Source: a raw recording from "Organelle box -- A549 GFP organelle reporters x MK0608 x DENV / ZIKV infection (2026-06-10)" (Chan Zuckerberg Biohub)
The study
Live A549 human lung adenocarcinoma cells carrying one GFP organelle marker and one mCherry virus reporter are imaged every 6 h by spinning-disk confocal, with or without virus, in MK-0608 (an inhibitor of viral genome replication) or DMSO vehicle.

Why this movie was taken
It is one of 16 fields of well D6 (Zika virus plus 30 µM MK-0608), for comparison with infected DMSO and uninfected wells; fields may overlap and are not independent replicates. Top left: GFP-G3BP1, a stress-granule marker (maximum projection, perhaps not the whole cell depth). Top right: label-free phase, one plane. Bottom left: mCherry pAL17, a ZIKV translocation sensor; from general knowledge, not the record, such sensors sit in the endoplasmic reticulum and move into the nucleus when cut by viral protease. Bottom right: merge, GFP green, mCherry magenta. Four frames, at 0, 6, 12 and 18 h after the first; filming began a few hours after virus addition, dose not given. 0.352 µm per pixel. Gamma 0.7, fixed contrast, bright parts may saturate; no bleaching, drift or focus correction. Cells can move, divide or detach unseen between frames.

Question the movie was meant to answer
Do the distributions of G3BP1 and the Zika sensor change over 18 h in virus-exposed cells given MK-0608, and if so, in which cells and when?

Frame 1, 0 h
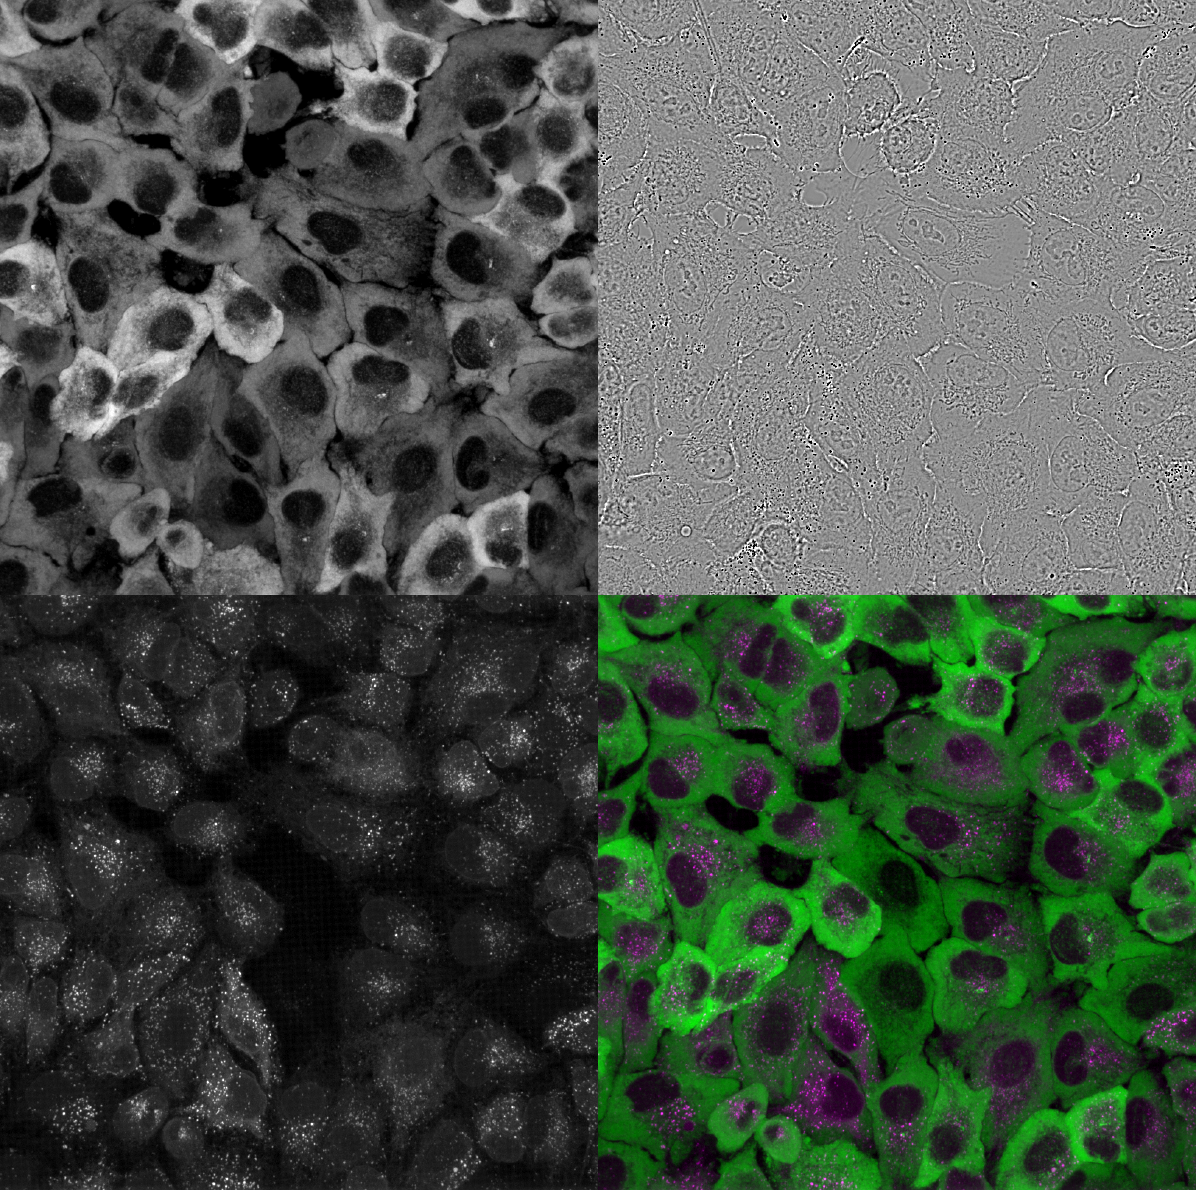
These A549 lung epithelial cells form a nearly confluent sheet exposed to Zika virus while MK-0608 should be blocking its replication. Zika's RNA genome is translated at the endoplasmic reticulum into a polyprotein that the viral NS2B-NS3 protease helps cut. MK-0608, a nucleoside analogue, should stop the viral polymerase from copying that genome, leaving little protease to cleave the sensor and send mCherry into nuclei. G3BP1, an RNA-binding protein, normally disperses through the cytoplasm and condenses with stalled mRNAs into stress granules when translation initiation is blocked; in other work, flaviviruses often suppress that response.

At this first time point, hours after virus addition, neither reporter signals a clear response. G3BP1 fills the cytoplasm and is largely excluded from nuclei, at levels that differ between cells, probably reflecting expression. A few cells hold one or several small juxtanuclear G3BP1 foci, too sparse to call a stress-granule response. The sensor lies mostly in puncta beside nuclei over a faint haze, without strong nuclear filling; the puncta may be lysosomal mCherry or sensor aggregates. A few central cells have G3BP1 but almost no sensor, so they cannot report protease. Two small, rounded neighbours near the lower edge could be recent daughters or detaching cells. Infection of individual cells cannot be judged yet.

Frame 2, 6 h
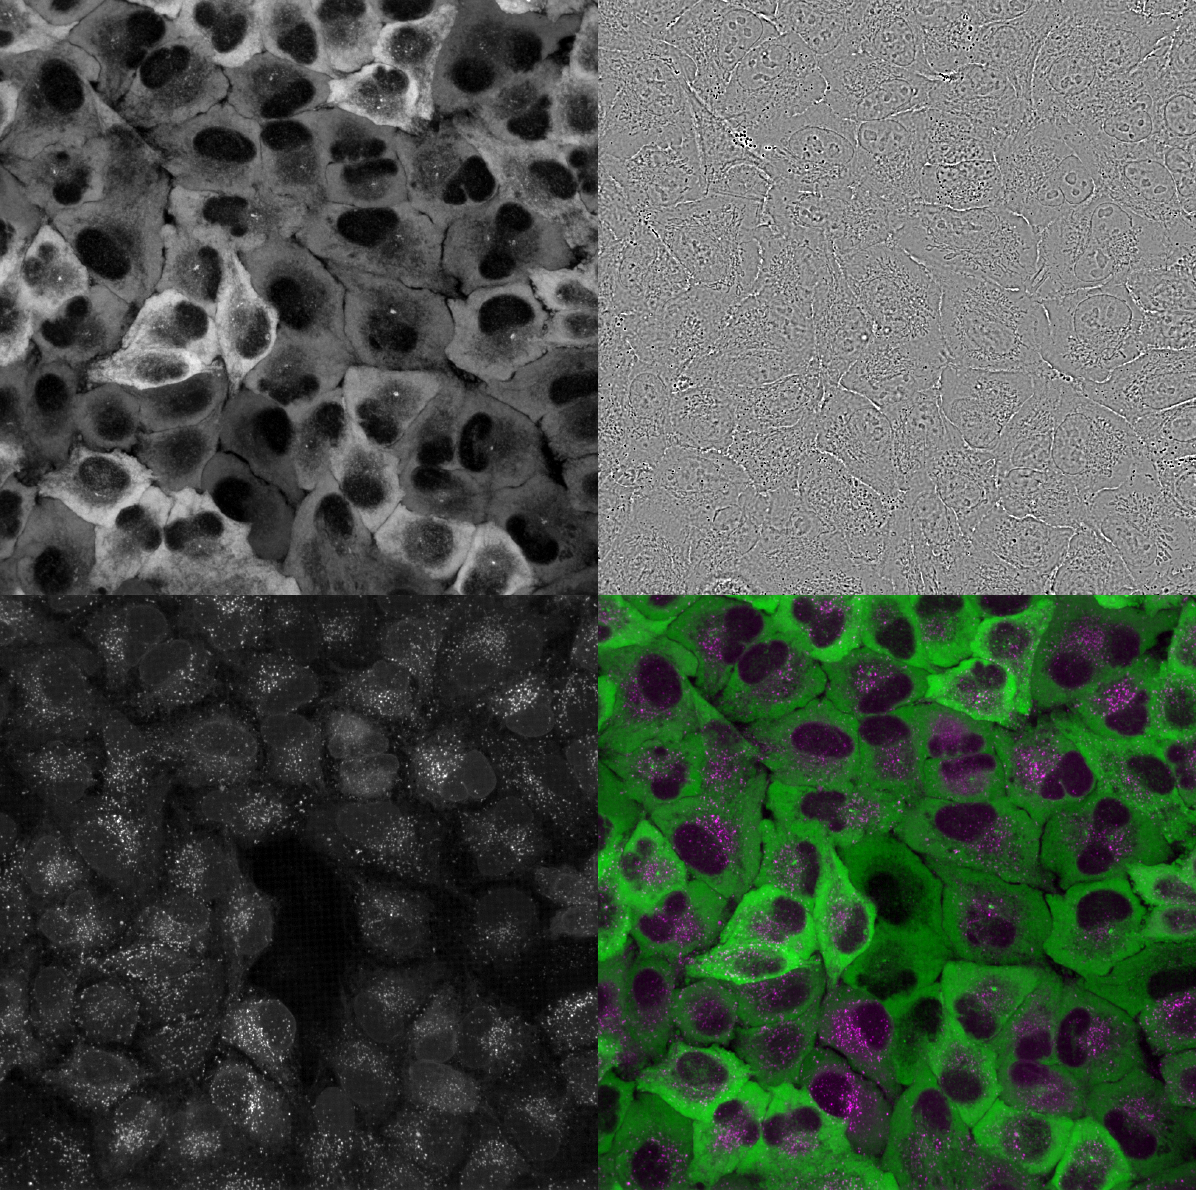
The sheet keeps growing and closing up, with no sign yet that Zika protease or a stress response has taken hold. Cells have spread into most of the gaps open at 0 h, and no rounded cells remain in view. Where the small rounded pair sat, two flat cells now lie side by side with similar G3BP1 levels, favouring recent daughters over detachment.

G3BP1 stays dispersed through the cytoplasm, with one or a few juxtanuclear foci in scattered cells, still short of a stress-granule response. The sensor remains mostly in perinuclear puncta. Two close pairs of cells, one in the upper centre and one toward the lower right, carry a brighter mCherry haze. Each lies where a single haze-rich cell lay at 0 h, so both are probably daughters of strong expressors. The haze sits beside their nuclei and along the nuclear rims, while the nuclear interiors are dimmer. That is the pattern of uncut sensor held in the endoplasmic reticulum, not of cleavage.

More nuclei look lobed or indented. Flavivirus replication might deform nuclei, but uninfected fields of these cells hold lobed nuclei too, so crowding or recent mitosis may suffice. The sensor-poor central cells remain uninformative.

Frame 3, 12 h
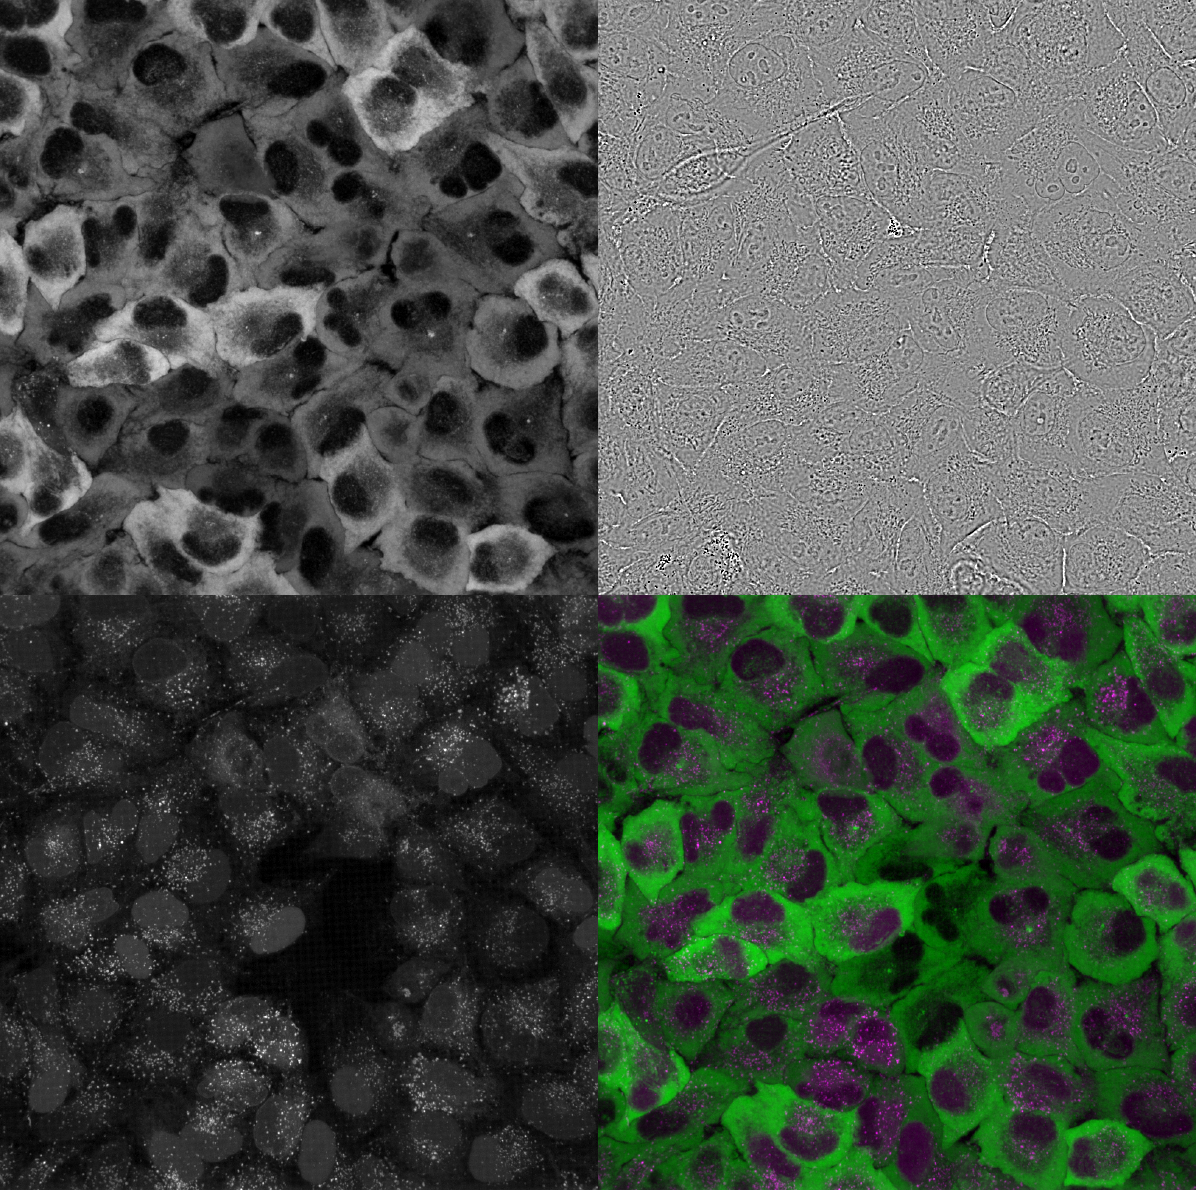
Zika protease has probably begun to cut the sensor: mCherry is entering nuclei in part of the sheet, while most cells still show no G3BP1 response. Several nuclei, clearest left of centre and along the lower part of the sheet, are now smooth mCherry-filled ovals. About 18 of 60 measured nuclear regions exceed twice the signal beside them, against 2 of 50 at 6 h. Uninfected fields, with or without MK-0608, have at most five such regions at this hour, so basal cleavage or rising expression alone is unlikely. Infected fields without the drug already reached similar numbers at 6 h, so MK-0608 seems to delay cleavage rather than prevent it. Protease translated from incoming genomes or from replication escaping the drug could supply it. Nuclei of the sensor-poor central cells stay dark, so the signal depends on the sensor. Perinuclear puncta persist. The haze-rich pair in the upper centre keeps its sensor in the cytoplasm and nuclear rims, so these cells probably hold little active protease.

G3BP1 remains dispersed in nearly all cells, with isolated juxtanuclear foci, but one dim cell at the left holds a scatter of small ones. Lobed nuclei remain common, even in a sensor-poor cell, so lobing does not require the sensor. Two small neighbouring cells right of centre could be recent daughters. Cells have shifted too much to trace most individually.

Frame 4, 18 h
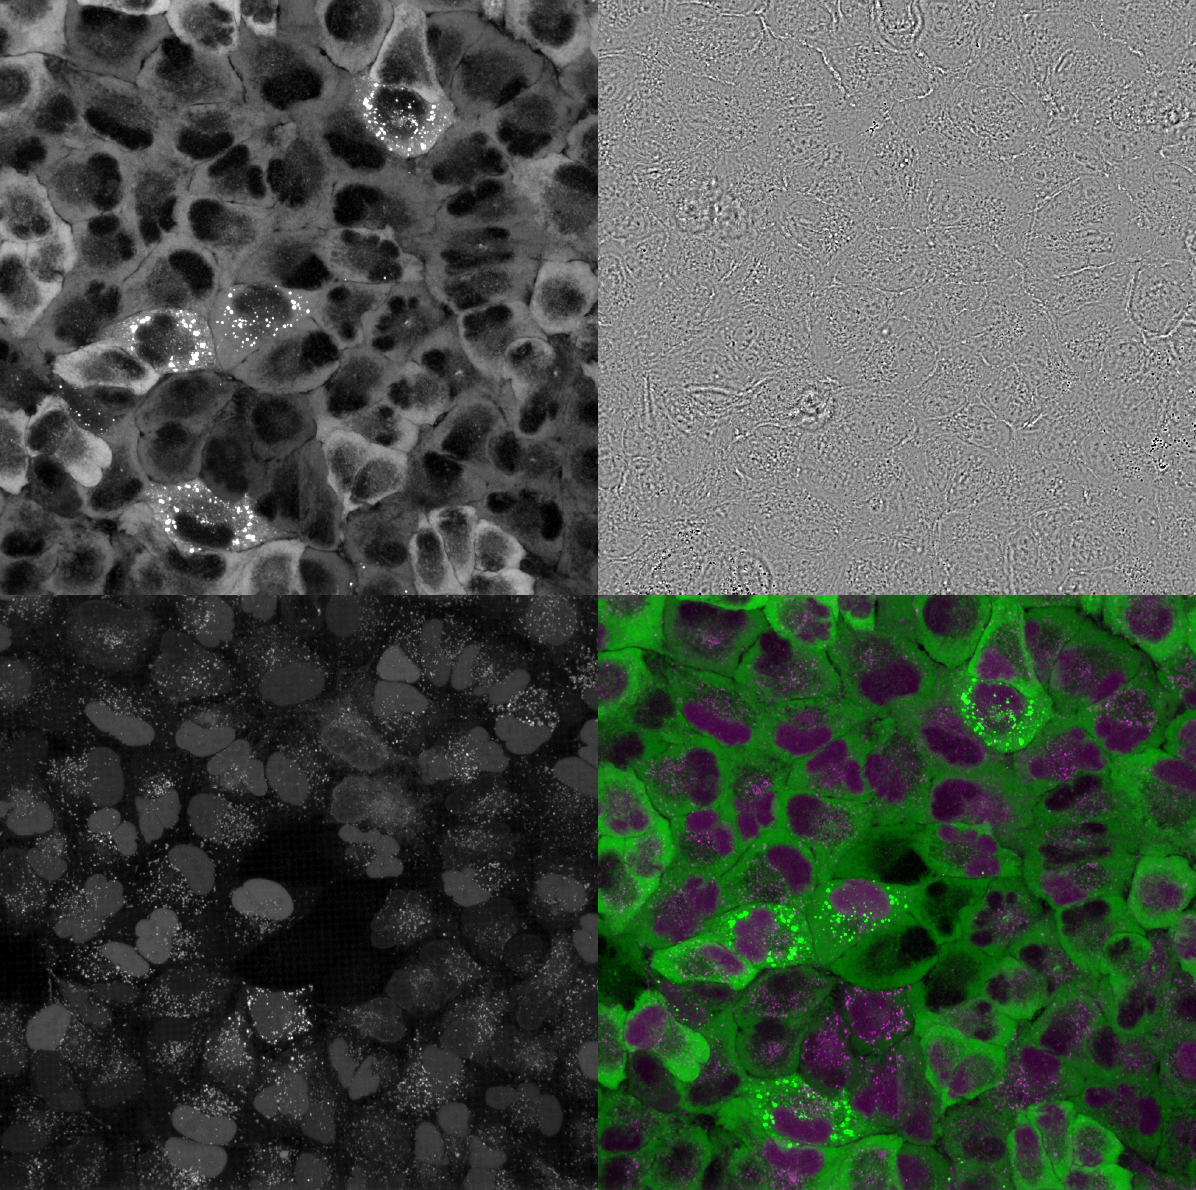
Four cells have switched to a stress-granule-like response: G3BP1 has condensed into dozens of cytoplasmic foci, and the cytoplasm between them has dimmed, most clearly in the left-centre pair, suggesting recruitment from the dispersed pool. All four lie where high-G3BP1 cells were at 12 h. High expression is not required, though: other bright cells remain diffuse, a dim left-hand cell still holds small scattered foci, and dim cells form foci in another field of this well.

Sensor mCherry now fills many more nuclei, about 32 of 62 measured regions, while the cytoplasmic haze around nuclei has fallen by about a quarter. That is the transfer expected from cleavage rather than rising expression. Granule cells have filled nuclei, one of them the brightest in view. Many sensor-filled nuclei sit in granule-free cells, so nuclear sensor does not predict granules. Sensor-poor central cells remain uninformative.

Uninfected fields, with or without MK-0608, show neither change through 18 h, so drug toxicity or basal cleavage alone is an unlikely cause. Infected fields without the drug show both changes earlier and in more cells. The simplest reading is infection slowed but not stopped by MK-0608. Double-stranded RNA could activate PKR and stall translation, but the foci might instead be RNase L-induced bodies, stress-granule-like condensates reported in flavivirus infections (PMC11234502). G3BP1 alone cannot separate them.

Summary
Zika's genome is translated into a polyprotein that includes its protease, which should release the ER-anchored sensor into nuclei. MK-0608 should limit genome copying and so protease supply. G3BP1 reports a separate arm: it condenses with mRNAs when translation initiation stalls. At 0 h the A549 cells held dispersed G3BP1, with isolated juxtanuclear foci, and mostly punctate perinuclear sensor. By 6 h they had closed most gaps, and neither reporter had responded; two haze-rich pairs, probably new daughters, kept their sensor outside the nuclei. By 12 h nearly a third of measured nuclei held at least twice the sensor signal beside them, and by 18 h about half did, while the cytoplasmic haze fell and puncta persisted. Between 12 and 18 h, four cells condensed G3BP1 into dozens of foci and their remaining cytoplasmic pool dimmed; a fifth, dim cell held smaller foci, probably already present at 12 h. The sheet stayed crowded and intact, without obvious widespread cell death. Comparison fields point to infection slowed, not stopped, by MK-0608: neither change appeared in uninfected fields, and both came earlier in infected DMSO fields.

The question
Yes, both distributions change. The sensor stays out of nuclei through 6 h, fills several by 12 h and many by 18 h. G3BP1 stays dispersed in nearly all cells through 12 h, then forms abundant foci in four by 18 h: a left-centre pair, one toward the upper right and one toward the lower left. All four had sensor-positive nuclei, but most sensor-positive cells lacked granules. Sensor-poor central cells cannot report cleavage. One uninfected field with MK-0608 and one with DMSO showed neither change through 18 h, so basal cleavage, crowding or drug toxicity alone is unlikely. Two infected DMSO fields had widespread nuclear sensor and some granule cells by 6 h, and many granule cells by 12 h; a second drug-treated field resembled this one. MK-0608 therefore seems to delay the response by roughly one 6 h interval and to limit granules. Incomplete block is plausible, since 30 µM is only a few times the half-inhibitory concentration reported in Vero cells (PMC4862633). With one well per condition and overlapping fields possible, this is a pattern, not a measured drug effect. Six-hour gaps hide exact onsets and most cell identities.

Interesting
1. Nuclear sensor seems to precede granules. At 12 h the cells lying where granule cells appeared at 18 h had sensor in their nuclei but dispersed G3BP1, most clearly the left-centre pair. Infected DMSO fields agree: at 6 h many nuclei were filled but few cells had granules. Protease activity might precede condensation. Confidence is moderate for the order, low for cause, because identities are probable. Test with 30-minute imaging, a cleavage-site mutant sensor and double-stranded RNA staining.

2. Granules are switch-like among neighbours. Granule cells at left centre and upper right touch bright cells whose G3BP1 stays diffuse, and dim cells form foci in another field of the well, so expression alone does not set the switch. The foci may be stress granules or RNase L-induced bodies, which resemble them (PMC11234502). Confidence in the contrast is high, in its cause low. Test for phosphorylated eIF2α, TIA1 and viral RNA, with PKR and RNase L knockouts and endogenous G3BP1.

3. Lobed nuclei become commoner after 0 h, including in sensor-poor cells. By a rough outline measure, irregular nuclei rose from about 30% to 60% here and to 70% in infected DMSO fields, while uninfected fields varied between about 27% and 50% without a steady rise. Infection may add to a lobing that these cells already show; replication compartments, crowding or failed division could contribute. Confidence is moderate for the trend, low for cause. Test by scoring lamin-stained nuclei against viral antigen in matched-density wells with and without virus and drug.

